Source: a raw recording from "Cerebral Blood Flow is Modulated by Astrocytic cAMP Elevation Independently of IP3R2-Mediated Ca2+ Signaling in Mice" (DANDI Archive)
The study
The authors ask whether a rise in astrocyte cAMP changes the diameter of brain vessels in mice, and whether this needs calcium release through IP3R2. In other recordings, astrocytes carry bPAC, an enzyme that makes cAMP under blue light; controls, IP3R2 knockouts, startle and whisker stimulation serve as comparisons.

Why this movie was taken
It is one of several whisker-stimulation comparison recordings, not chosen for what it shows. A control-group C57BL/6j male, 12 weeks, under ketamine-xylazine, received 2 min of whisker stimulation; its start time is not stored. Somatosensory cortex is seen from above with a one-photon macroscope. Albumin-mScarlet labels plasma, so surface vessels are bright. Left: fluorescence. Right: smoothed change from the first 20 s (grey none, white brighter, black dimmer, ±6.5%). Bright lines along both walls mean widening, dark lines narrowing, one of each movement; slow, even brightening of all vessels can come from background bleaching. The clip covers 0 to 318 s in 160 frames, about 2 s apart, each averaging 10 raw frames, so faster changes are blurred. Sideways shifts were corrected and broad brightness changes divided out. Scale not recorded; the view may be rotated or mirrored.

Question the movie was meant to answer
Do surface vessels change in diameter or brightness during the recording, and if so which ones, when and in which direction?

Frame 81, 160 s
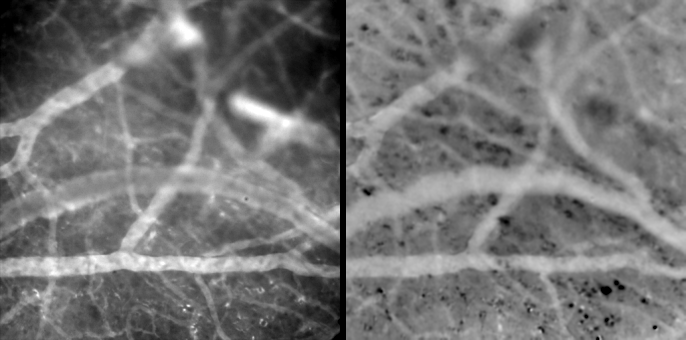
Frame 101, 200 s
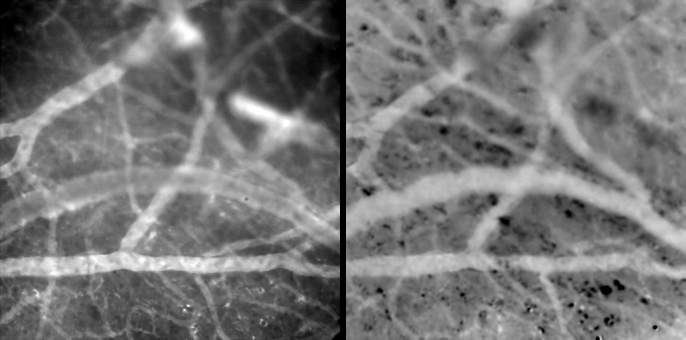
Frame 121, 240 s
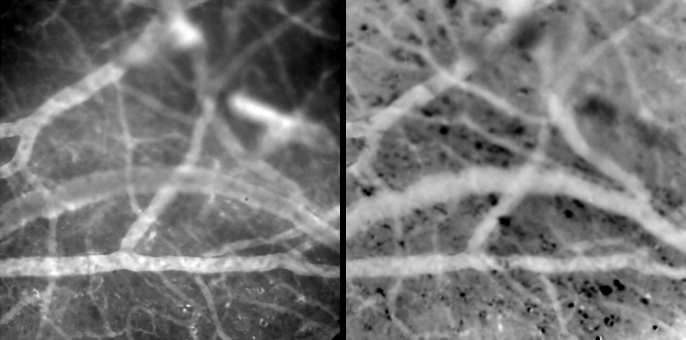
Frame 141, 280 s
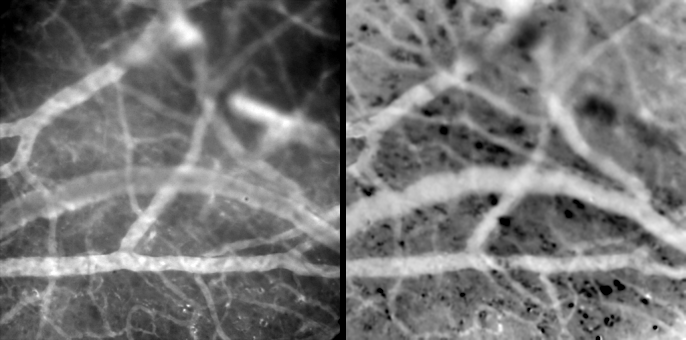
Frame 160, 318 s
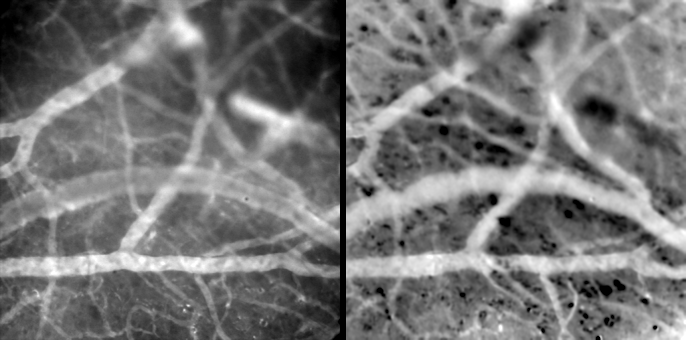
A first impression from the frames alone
A venous tributary suddenly loses its core signal and keeps bright margins just as its side vessel flashes. Seen: after more than 250 s of slow, even brightening, the tributary darkens along its centre (clear at 308 s as two pale margins round a dim core) and is fully bright by 316-318 s. Earlier notes place the thin-vessel flashes at 302-304 and 310 s, and the feeder's recovery before the tributary's. The arch and the arteries do not change with it. Established: red cells exclude labelled plasma, and streams in small veins can run side by side without mixing. Inference: a red-cell-rich stream released from one feeder passed down the core, paired with a plasma-rich diversion into the thin vessel. The event lasts about 10 s, so it is a change in feeder supply rather than a single passing cluster. It may be linked to no arterial event at all.

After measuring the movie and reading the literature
One vein's central stream darkens for ten seconds
Once, in one mouse recording, the stream entering a brain vein from one side branch abruptly turned dark for about ten seconds and then cleared while neighbouring streams in the same vein did not, perhaps because that branch briefly delivered blood with less labelled plasma and more red cells.

Cortical veins collect blood from many branches, and slow incoming streams can run side by side unmixed (established knowledge). Here plasma is labelled, so a stream with more red cells should look darker.

The observation holds, once, in 1 of 6 recordings. A central band along one venous path darkens at 306 s, stays dark for five frames and is bright again at 316 s. It runs from feeders at the top right, down the tributary, to one side of the arching vein. The drop is many times baseline scatter.

Could processing have made it? Not the event: it appears in the left fluorescence panel as well as the change panel, follows one vessel path, and comes without shift, focus change or repeated frames. Processing does explain the pale surroundings: dividing out broad brightness lifts tissue by a similar amount out to about 60 px. Averaging ten raw frames hides anything faster than 2 s, so flicker within the dark period or a quick travelling front cannot be seen.

The pale margins are therefore mostly streams that stayed as they were; the left one rises little more than the halo and the right one falls slightly. The thin upper vessel is not an exit for diverted plasma. Before the event its signal follows the left layer of the tributary below the junction (r 0.51), not the right layer or the feeder above, with a shift-test p of 0.007. It is another feeder. It also flashed at 40 and 194-196 s without a dark event, so the pairing is one coincidence.

I infer that one feeder's supply changed and was carried as its own layer. Continuity, the earlier recovery of the right-hand feeder and the layering test support this. Two measurements go against it or fail to help: sub-frame lags along the tributary are no larger than those in ordinary frames, so I withdraw them, and the band's summed deficit roughly halves downstream. The first reader's refuting test, travel against drainage, was not met, but neither was travel with drainage resolved in the tributary.

That the stream was red-cell-rich is untested. Lower oxygen could look alike in one colour. The trigger is out of view and the stimulus time is unknown.

No comparable event occurs in 0 of 5 other movies. The source paper could not be opened. The nearest paper opened, PMC6750893, covers fluctuating red-cell share in capillaries; what remains new is a single abrupt ten-second step seen in a surface vein.

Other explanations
Lower oxygen in that stream: deoxyhaemoglobin absorbs more near 560 nm (established knowledge); same layering, different cause; not testable in one colour; about 20%.
Narrowing or collapse of the visible feeder: about 7%. The band is central in the tributary and enters a wider vein, but feeder wall positions were not measured independently of brightness.
Stopped flow with standing dark blood: about 5%. Neighbouring streams should refill the space, but without a resolved lag it is not excluded by timing within the tributary.
Focus, motion, bleaching, stray light, splice: below 1%.
First reader's 'plasma diverted into the thin vessel': not supported. The thin vessel behaves as a side feeder entering the left layer, and it flashed at 40 and 194-196 s with no dark event. 14% of 6-frame windows contain a flash, 2.6% three or more, counting the event itself; so timing association is suggestive at most, from one event.

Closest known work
All opened as passages, not whole.
Nearest: PMC6750893: red cells divide unevenly, so haematocrit differs between brain capillaries and fluctuates; it states that knowledge of temporal fluctuations is limited. Same: changing red-cell share of a branch. Differs: capillaries and simulation, no surface vein. Left as new: one abrupt 10 s step seen as a layer in a pial vein.
PMC12340613: transient capillary stalls with rapid recovery in mouse cortex; a possible upstream trigger, no downstream vein followed.
PMC10487464: same label and macroscope approach, arteriole diameters; no vein layers in the passages.
PMC9606131: the label; red cells are dark gaps in capillaries.
PMC10944460: 'parallel venous streams' are two vessels, not layers.
Unmixed layering after venous junctions is recalled as classical; checks returned no paper testing it in pial veins.

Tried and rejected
Sub-frame travel (claimed in my first version, now withdrawn): lags over 250 px were 0.16 s at onset and 0.44 s at recovery, but ordinary frames give slopes of -0.28 to 0.32 s (max 0.44), a null frame inside the event gives 0.21 s with a block interval excluding zero, and two other recovery measures give 0.03 and 0.05, i.e. none. Bright margins as plasma gain: rejected. Conservation of signal along the band: failed. Thin vessel as recipient: not supported. Script in a check crashed and was rerun as a check. Not possible here: raw 5 Hz frames, labelled red cells, second wavelength, scale, stimulus time, the upstream source.

